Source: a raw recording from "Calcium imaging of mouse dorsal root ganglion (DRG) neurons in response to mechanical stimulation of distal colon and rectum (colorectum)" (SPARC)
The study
The authors remove colorectum, spinal nerves and attached T12 to S1 DRGs, keep them in Krebs solution at 32–34°C, stimulate the colorectum mechanically, then chemically, and image sensory neurons to learn which respond and in which ganglia.

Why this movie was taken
One of many recordings, not chosen for its content, collected to survey ganglia, mice and stimuli. This is the L5 DRG of a 15.7-week female, saline group (not explained). The stimulus, inferred from the file name, is probably graded colorectal distension (steps from 15 to 60 mmHg); onset times are not recorded. VGLUT2 neurons express GCaMP6f (brighter when calcium rises); few neurons in a ganglion serve the colon. Top: widefield fluorescence, reduced in size. Bottom: same field, aligned, each spot's rise over its baseline relative to surroundings (black none, white 4%), lightly smoothed; it hides field-wide changes, and movement, focus shifts or debris can light it; rings or crescents are probably dust. 175 frames, 0 to about 35 s (timed from this mouse's other recordings), one in 12 kept, so brief events may be missed. Scale unknown.

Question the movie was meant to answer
Do any neurons in this ganglion change their calcium signal during the recording, and if so, which and when?

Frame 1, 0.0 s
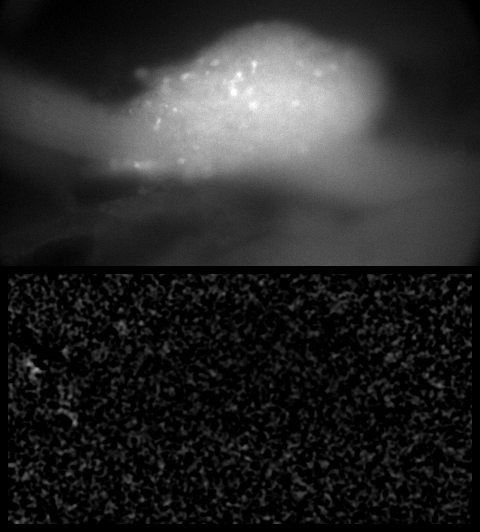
The L5 ganglion holds the cell bodies of sensory neurons, each sending one axon branch outward to the periphery and another through the dorsal root to the spinal cord. When a mechanosensitive ending in the colorectal wall is stretched, its channels depolarise it and action potentials travel toward the cord. Spikes that invade the soma open voltage-gated calcium channels, and in VGLUT2 neurons the calcium that enters brightens GCaMP6f within a fraction of a second, then clears over about a second or longer. Distension, if that is the stimulus here, therefore asks which somata receive spikes from the gut. In other work, mouse colorectal afferents concentrate in thoracolumbar and lumbosacral ganglia, with L5 contributing few, so responders may be rare or absent.

At the start the ganglion appears quiet. The swollen body glows diffusely, with nerve or root trunks leaving both ends, and a scatter of somata stands out, mostly toward one side. Their brightness probably reflects strong indicator expression, higher resting calcium or a superficial position, and does not by itself show firing. The change map supports rest: no soma-sized spot rises above noise within the ganglion. The faint patch and crescent lie over the trunk and its margin, away from the somata, and are probably movement or dust.

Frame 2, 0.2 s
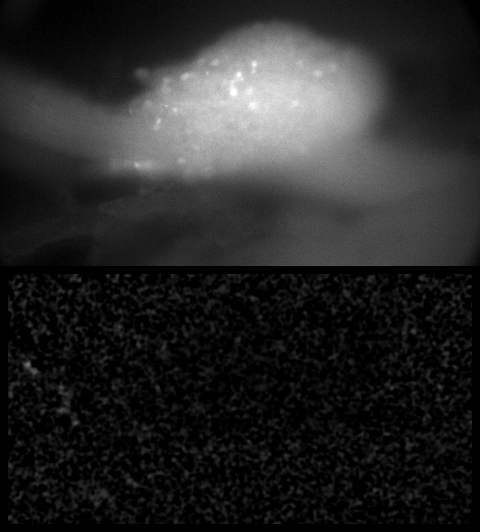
The L5 somata stay at rest over this fifth of a second. GCaMP6f rises fast enough that a neuron receiving a burst of spikes should already have begun to brighten, yet no soma-sized spot emerges within the ganglion, and the bright somata keep their places and relative brightness. Either no strong afferent volley has reached these cell bodies, or any firing is too sparse to lift somatic calcium above the noise. Deep neurons, blurred by the tissue above them, could also be missed.

The patch and broken crescent over the nerve or root trunk persist but fade slightly. Axons there could in principle carry calcium signals, but these marks do not travel along the trunk or lead to a responding soma, so movement or dust remains the likelier cause.

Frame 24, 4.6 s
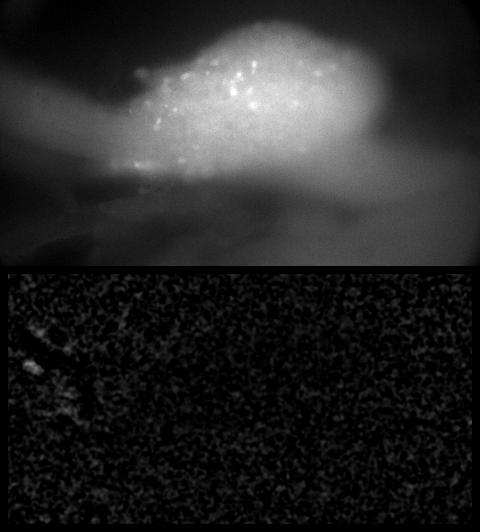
Most L5 somata remain at rest through 4.6 s, a more telling silence than the earlier fraction of a second. A neuron firing steadily during a held distension should keep its somatic calcium raised for as long as the spikes arrive, yet no spot persists within the ganglion, and the bright somata keep their relative brightness. The one hint is a faint patch of about 0.5% just inside the ganglion's crest, which rises near 1.8–2.0 s and is gone by about 3 s. It could be a few spikes in a deep or dim neuron, but it barely clears the noise. Either the stimulus has not begun, or it recruits no visible L5 neuron strongly.

The trunk patches wax and wane: they are strong near 2.0 s, weak by 2.8 s and strong again from 4.0 to 4.6 s, each time beside a band that has dimmed. Axonal calcium entry would not readily explain such paired gain and loss, so slight movement of the trunk against fixed dust or shading is more likely. A faint spot just off the ganglion's shoulder also flickers, outside any clear soma.

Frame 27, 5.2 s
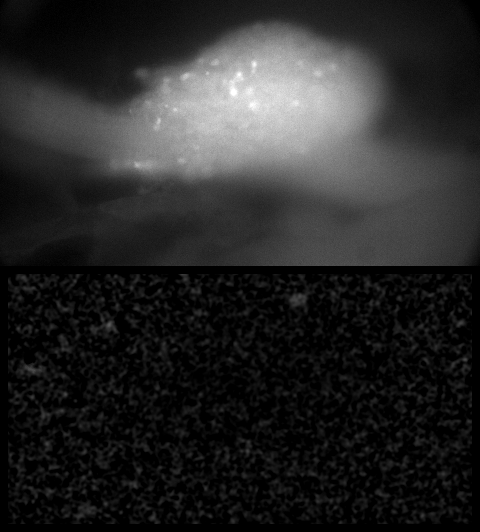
One L5 neuron may now be receiving spikes: a faint, soma-sized rise grows at the ganglion's crest, just inside its margin, in the same place as the hint near 2.0 s. It is barely detectable at 4.8 s and builds over the next 0.4 s to about 1%, roughly twice the earlier hint. That growth in one place could be GCaMP6f reporting calcium entry as spikes reach a cell body, with calcium accumulating faster than pumps and buffers remove it. The patch is soft-edged and no distinct soma stands out there at rest, which would suit a neuron below the focal plane, blurred by the tissue above it. Slight movement of the sloping edge could also explain it. A rise that peaks and decays smoothly would favour a neuron.

The bright somata remain at rest. Over the trunk, the patches fade while the dimmed band beside them recovers. This joint return toward baseline supports movement there rather than axonal calcium, and means the tissue was shifting as the crest spot appeared.

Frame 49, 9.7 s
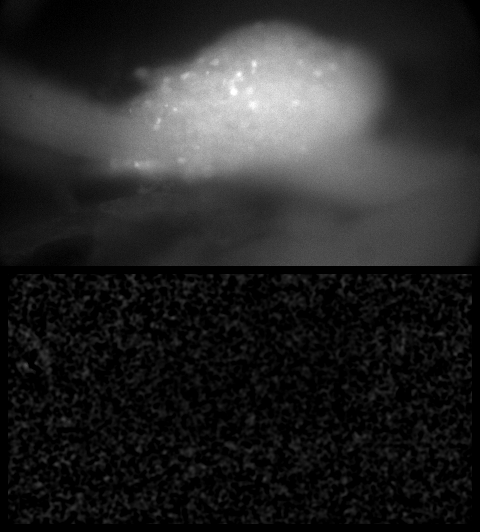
The suspected neuron at the crest margin probably fires twice. Its signal peaks at about 5.4 s, decays to near noise by 6.4 s, climbs again in the same place to a second peak near 7.5 s, and then declines steadily, reaching baseline by about 9 s. This peak-and-decay form is what separate spike bursts in one soma should give: in the same kind of preparation, GCaMP6f in DRG somata usually returns to baseline within 1–2 s [PMC6513768]. The rise stays near 1% and soft-edged, probably because the cell lies deep and its light is diluted by the ganglion's glow.

Movement explains it less well. A mark on the tissue below the ganglion brightens over part of the same period, but it stays raised at 6.2–6.4 s when the crest signal is almost lost, and the mark off the shoulder is strong at 8.5 s as the crest fades. The position on the sloping margin still calls for caution.

The bright somata show no lasting rise, so any recruitment is sparse. The trunk patches keep changing shape and place, with no orderly spread toward the ganglion, again favouring movement over axonal calcium.

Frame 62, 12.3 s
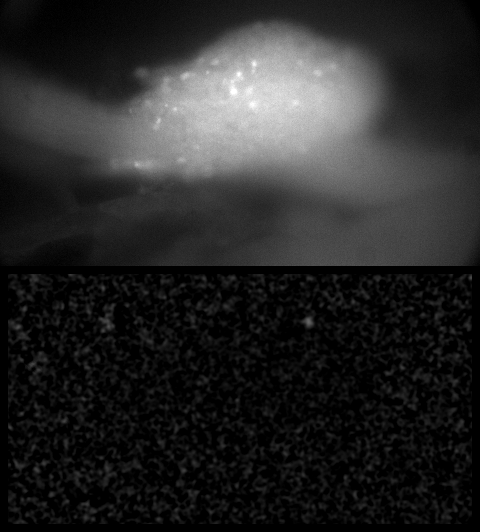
A second L5 neuron now fires, in the clearest response so far. A compact, soma-sized disc lights up high in the ganglion, on the crest side away from the cluster of bright somata. It lies two to three cell widths deeper than the spot on the crest margin, so it is a different cell, and that first spot stays dark. It begins near 11.1 s, reaches its peak by 11.5 s and holds through 12.3 s, at about 2% above the surrounding ganglion in the fluorescence itself. GCaMP6f would give this step and plateau if spikes kept arriving for about a second, so that calcium entry balanced clearance; a single brief burst should already be fading.

Movement is a poor explanation. The disc has no dimmed partner, as displaced tissue would have, and it holds steady while the trunk patches and the mark off the shoulder come and go. The small size of the rise fits a cell that is not distinct at rest, seen through the widefield glow of its neighbours. Whether the spikes come from the colorectum is unknown without a stimulus time. The bright somata remain at rest.

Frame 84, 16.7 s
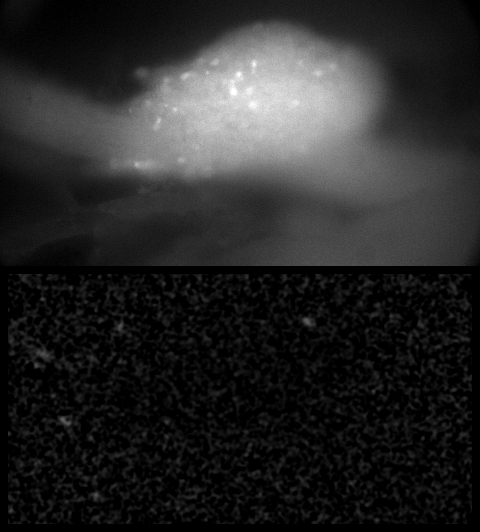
The second crest neuron fires in repeated bursts rather than steadily. Its first transient decays from 12.5 s and is gone by about 13.2 s, a smooth fall of under a second as calcium is cleared. A smaller transient, about half as strong, peaks near 14.5 s, and a third starts at about 16.1 s and peaks near 16.5 s, almost as strong as the first. All three lie in exactly the same place and share a fast rise and slower fall, the signature of one soma receiving separate groups of spikes. Colorectal afferents often answer a seconds-long stimulus near threshold with only a few spikes [PMC6513768], so this pattern could suit a weakly driven visceral afferent, although spontaneous or non-colonic firing would look the same.

Marks on the trunk, off the shoulder and on the tissue below also flicker, but out of step: the lower-tissue mark is strong at 12.5 and again near 15.7 s, when this cell is fading or silent. The crest-margin neuron shows no new rise, and the bright somata stay at rest, so recruitment remains sparse.

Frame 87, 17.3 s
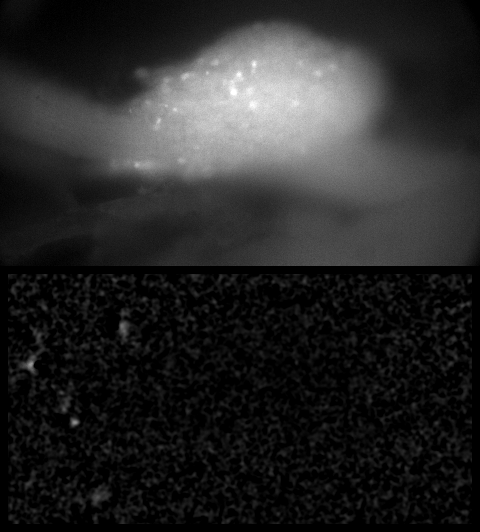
The second crest neuron clears its calcium: its rise of about 1% falls step by step from the 16.5 s peak, through half strength at 17.1 s, to nearly noise at 17.3 s. Firing has probably stopped, and pumps and buffers have returned the soma toward rest in about 0.8 s. That is on the quick side for GCaMP6f in these somata, though a signal this small soon sinks into the noise.

Meanwhile the marks over the trunk, off the shoulder and on the tissue below the ganglion strengthen. The crest signal falls just as the movement signal grows, so one recurring shift cannot light them all, and the neuronal reading gains support. The trunk marks themselves fit movement better than axonal calcium: bright and dark areas lie side by side, and a dark speck on the trunk shifts relative to the somata. The crest-margin neuron and the bright somata remain at rest.

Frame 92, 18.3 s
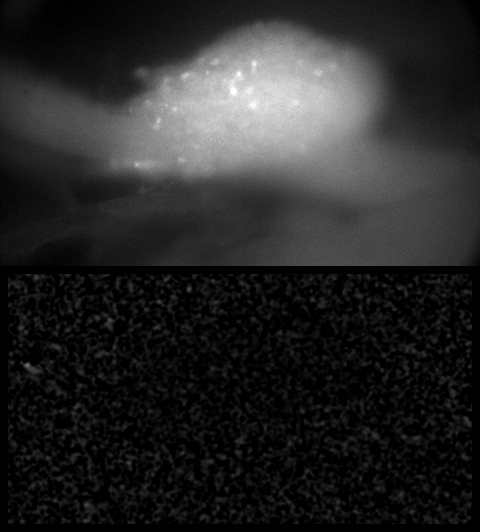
No L5 soma gives a clear response over this second, and this silence is cleaner than earlier ones because most of the movement signal also disappears. The second crest neuron shows at most a faint flicker near 17.8 s, within reach of noise, so its burst at 16.5 s is not followed by another of similar size. The crest-margin neuron and the bright somata show no rise that would report spikes reaching them.

The marks over the trunk, off the shoulder and on the tissue below the ganglion fade together after about 17.9 s, leaving only a small remnant on the trunk at 18.3 s. Structures that share no cells or axons would hardly clear calcium in step, so the preparation has probably drifted back toward its baseline position after a slow shift, perhaps from flow of the bath or a tug from the gut. If distension caused that tug, the crest neuron's burst came just before its strongest phase, but the stimulus timing is unknown.

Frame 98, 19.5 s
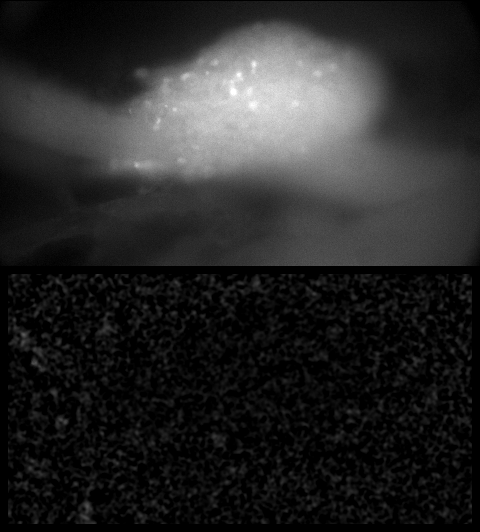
A third, fainter L5 cell may now be firing. A soft patch about the size of a soma appears near the ganglion's lower margin at 19.3 s and reaches about 0.5% by 19.5 s, just clear of the noise at that place. It matches no distinct soma, so if it is a neuron it lies deep or expresses little indicator. The tissue below also lights at 19.5 s and the margin is a steep edge, so movement cannot be excluded yet.

Both crest neurons are quiet, the second for more than two seconds. Its bursts have not settled into the sustained firing expected of a slowly adapting afferent under a held stretch. The bright somata also keep their relative brightness.

The tissue was probably near its baseline position only briefly. The trunk remnant is almost gone by 18.9 s, then weak patches return by 19.3–19.5 s over the trunk, off the shoulder and on the tissue below. Their near-joint return at separate places, one outside the ganglion, again suits a small shift of the preparation better than axonal calcium.

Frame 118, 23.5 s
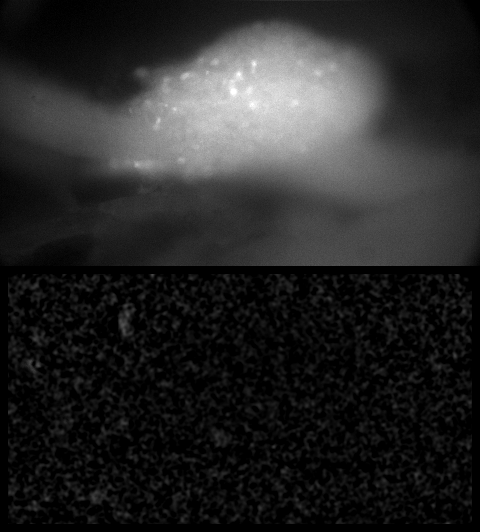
The faint cell suspected at the lower margin gains support. Its patch fades over about half a second after 19.7 s, stays near noise for three seconds, and returns in the same place at 23.3–23.5 s, again to about 0.5%. A deep neuron receiving two separate groups of spikes would do this. The tissue mark nearest below is lit with the first rise but almost dark during the second, so one shared shift does not explain both. In another recording of this ganglion, made during mucosal shear, the same place lights in brief transients of similar or greater size, which also favours a real cell. The signal is still small and lies where tissue brightness falls away steeply, so confidence is limited.

Both crest neurons stay quiet, the second for about six seconds, and the bright somata show no local calcium rise.

The strongest mark, at 23.5 s, lies just off the shoulder, outside any clear soma. The trunk marks wax and wane, and at 23.5 s one lies beside a dark speck, which favours moving debris over axonal calcium.

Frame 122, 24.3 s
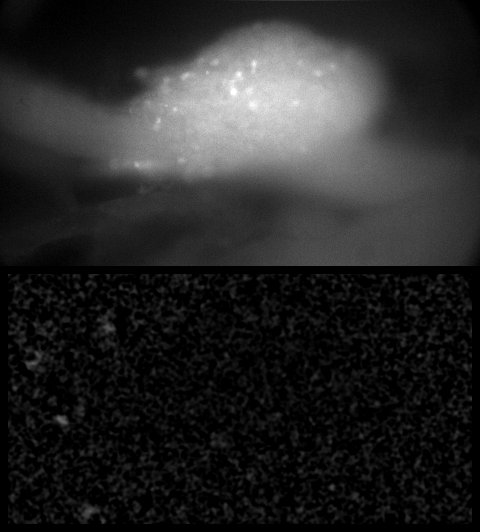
The suspected lower-margin neuron now appears to be clearing calcium. Its patch peaks at about 0.5% at 23.5–23.7 s and then declines gradually, to about 0.4% at 24.3 s, in one fixed place. A gradual fall of this kind is what a soma shows as pumps and buffers remove calcium, whereas the movement marks around it jump between frames. The signal remains close to noise. Both crest neurons are silent, the second for about seven seconds, and the bright somata keep their relative brightness.

The stronger changes lie outside the ganglion's cell bodies. The mark off the shoulder shifts sideways by 24.1 s and leaves a dimmed area where it had been. Calcium clearance in one cell would not carry a signal to new ground, so moving debris or tissue is more likely there. A dark band crosses the trunk at 23.7–23.9 s and then clears, while a compact spot strengthens at the trunk's lower edge by 24.3 s. Axonal calcium cannot be excluded for that spot, but nothing links it to a responding soma.

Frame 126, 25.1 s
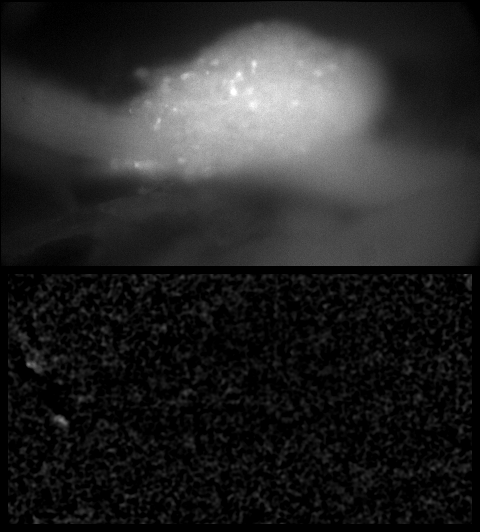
The suspected lower-margin neuron returns to rest: its faint rise keeps falling through 24.7 s and is lost in the noise by about 24.9–25.1 s. The whole decay takes a little over a second, within the 1–2 s usual for GCaMP6f in DRG somata [PMC6513768]. Both crest neurons stay silent, the second for about eight seconds, and the bright somata show no local calcium rise.

The preparation shifts abruptly between 24.7 and 24.9 s: blank edges appear where the aligned image has been moved. The shoulder mark vanishes and the mark on the tissue below nearly does in the same 0.2 s. GCaMP6f in unrelated structures would be unlikely to clear so quickly and together.

The spot at the trunk's lower edge persists, which alone could suit a sustained calcium rise in axons. However, it does not spread along the trunk, and a dimmed area lies between it and the patch higher on the trunk. That paired gain and loss favours displacement of the trunk or debris.

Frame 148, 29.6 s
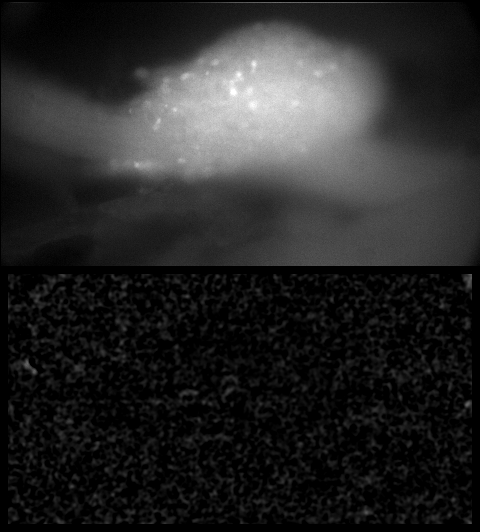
The L5 somata show no convincing response over these 4.5 s, although two faint marks now persist inside the ganglion, beneath the brightest cluster of somata. They begin with the abrupt shift and are clear from 25.9 to 29.6 s, long enough to suit sustained calcium entry in two firing neurons. However, both are open arcs curving the same way, whereas GCaMP6f filling a soma should give a compact disc like the one seen in the second crest neuron, and neither matches a distinct cell body. The image edges stay blank over the same seconds, so the ganglion is probably held in a displaced position relative to fixed dust.

The crest and lower-margin neurons stay quiet, the second crest cell now for about 12 s, and the bright somata show no local rise. The spot at the trunk's lower edge waxes and wanes, strongest at 26.6 s, faint or lost at 27.4 s and from 28.2 s, back at 28.8 s and weak again by 29.6 s. This removes the support its earlier persistence gave to sustained axonal calcium.

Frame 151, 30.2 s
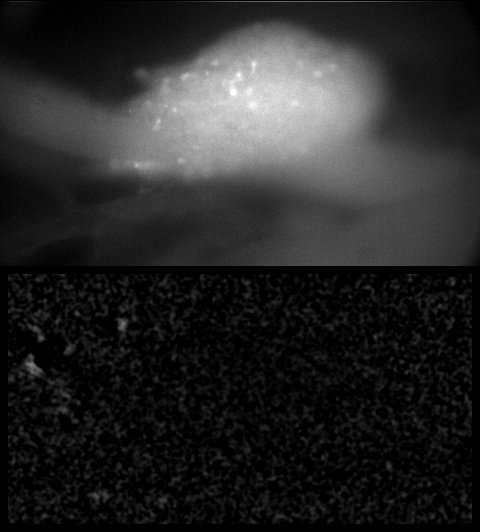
The L5 somata remain at rest, and the two arcs beneath the bright cluster now look still less like firing neurons. After lasting more than four seconds, both fade almost into the noise at 29.8–30.0 s, just as the blank side edge of the aligned image fills in. Two neurons could stop firing together, but a raised somatic calcium level would usually decay more gradually, and only displaced dust would be tied to the position of the image.

As the arcs disappear, the mark off the shoulder returns and the trunk patches strengthen through 30.2 s, along with a faint mark on the tissue below. This exchange suggests that the preparation is moving back toward the position it left at 24.7–24.9 s. On the trunk, a dimmed area deepens between the growing patches, again favouring displacement over axonal calcium.

The second crest neuron has now been silent for about 13 s, the other two candidates are quiet, and the bright somata show no local rise.

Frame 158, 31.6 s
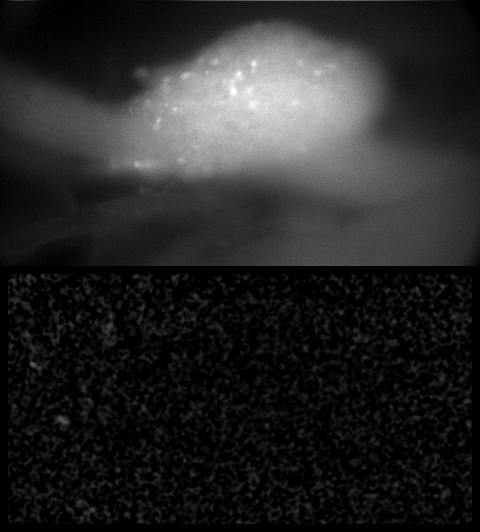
The L5 somata stay at rest for another 1.4 s. The second crest neuron has been silent for over 14 s, the crest-margin and lower-margin candidates are quiet too, and the bright somata show no local rise, so no new spikes are seen reaching this ganglion.

The trunk patches peak near 30.4 s, then shrink almost to noise by 31.4 s, while the dimmed band between them fills in and the shoulder mark fades. Gain and loss cancelling together again fits the trunk sliding back rather than axons clearing calcium. The two arcs inside the ganglion do not return as these marks fade, so the preparation probably moves among several positions, or through focus, rather than swapping between two.

The spot at the trunk's lower edge reappears abruptly at 31.6 s. Axons firing in a burst could do this, but its on-off history and the lack of any soma responding at the same moment make movement or debris likelier.

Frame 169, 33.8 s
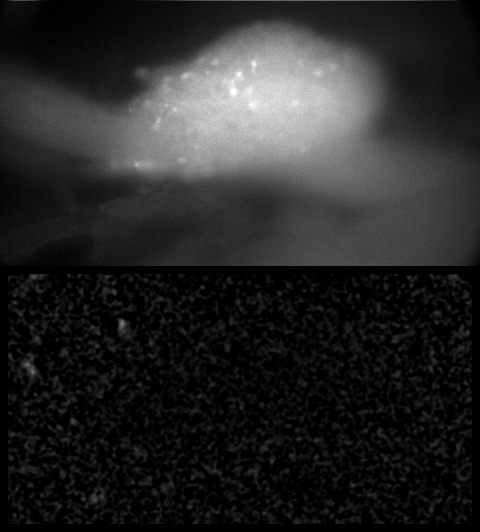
The L5 somata remain at rest for another 2.2 s, leaving little of the recording in which a further response could appear. The second crest neuron has been silent for about 17 s, the other two candidates are also quiet, and the bright somata show no local calcium rise. If the gut is being distended now, it recruits no detectable afferent here.

The spot at the trunk's lower edge peaks near 32.0 s and decays over about a second, which alone could resemble axons clearing calcium after a burst. However, it also creeps slightly toward the ganglion as it shrinks. Even slow C-fibre spikes would cross this distance in milliseconds, so shifting tissue or debris is likelier. Higher on the trunk, crescents wrap a dark core and change their opening from frame to frame, as expected of a speck displaced against its baseline position. The shoulder mark persists with changing shape from about 32 s and is strong at 33.8 s, still outside any clear soma.

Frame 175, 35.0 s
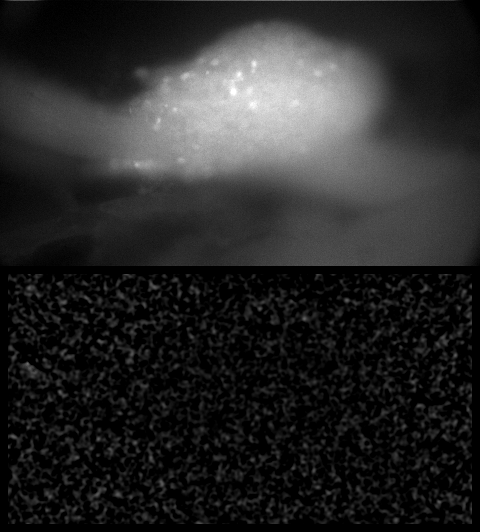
The L5 somata end the recording at rest. The second crest neuron has been silent for about 18 s, and the bright somata show no local rise; the coarser speckle at 35.0 s covers the whole field, so it is noise rather than a late, widespread response. The shoulder mark is gone by 34.2 s. The trunk patch peaks at 34.0 s beside a dimmed band, vanishes, and returns weakly from 34.8 s, while the lower-edge spot shows only briefly at 34.4–34.6 s. These again fit movement better than axonal calcium.

Overall, one neuron very probably fires: the second crest cell, at about 11–13 s, weakly at 14.5 s and again at 16–17 s. A blurred cell at the crest margin probably fires near 5.4 and 7.5 s, and a faint one at the lower margin possibly near 19.5 and 23.5 s. So few active cells suit L5, which held only 7 of 791 colorectal afferents in a comparable survey [PMC6513768]. Nothing here shows that the gut drove them, and deep neurons, brief transients or slow field-wide calcium changes could have escaped detection.

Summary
The L5 ganglion houses sensory cell bodies whose axons run from the periphery to the spinal cord. Colorectal stretch can make endings fire; spikes reaching a VGLUT2 soma admit calcium, and GCaMP6f brightens. Here nearly all somata stay at rest for 35 s. The bright cell bodies keep their relative brightness from 0 to 35.0 s, consistent with stable resting fluorescence rather than bursts.

Three other places change. A soft patch at the crest margin peaks near 5.4 and 7.5 s, after a hint near 2.0 s. A compact disc two to three cell widths deeper rises by about 2% over its surroundings at 11.1–13 s, weakly at 14.5 s, and again at 16.1–17.3 s. A faint patch at the lower margin appears near 19.5 s and at 23.3–24.7 s. Two arcs beneath the bright cluster (about 25–29.8 s) last only while the aligned image is displaced, so they are probably dust. Marks over the trunk and off the shoulder recur beside dimmed areas and reflect movement; none spreads to a responding soma.

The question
Yes, in a very few cells. The deeper crest neuron is the convincing one: a fixed, soma-sized disc with fast rises and decays of about a second, out of step with the movement marks. The crest-margin cell is probable; it has the right time course but is blurred and lies on a sloping edge. The lower-margin cell is only possible here, near noise, though the same place flashes in a shear recording of this ganglion. Such sparse activity suits L5, which held 0.9% of 791 colorectal afferents in a comparable survey [PMC6513768]. Without stimulus times, evoked firing cannot be told from spontaneous firing or input from elsewhere. Deep cells, brief or weak transients and field-wide changes could be missed.

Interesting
1. A few somata are far brighter than their neighbours, mostly toward one end of the ganglion, yet none of these fires detectably; the active cells are indistinct at rest. Brightness could reflect subtype, reporter level, resting calcium or depth. Optical sectioning, a calcium-independent marker and subtype staining would separate these.

2. The crest neurons fire in turn, one at 5–8.5 s and the other at 11–17 s. Rising distension steps might recruit cells of different threshold, or both may fire spontaneously. The order is clear, its cause a guess. In a second distension recording of this ganglion, probably at another depth, both places stay quiet while a different crest cell fires for about two seconds. Pressure traces aligned to full-rate signals at one depth, with repeats, would decide.

3. The tissue shifts recurrently, and from 24.9 s blank edges show where alignment moved the image. Gut contraction or distension might pull the ganglion through its nerve. Displacement is clear, gut origin a guess, since bath flow or stage movement could do the same. Recording alignment offsets with colorectal pressure, before and after relaxing the gut muscle or stopping flow, would discriminate.

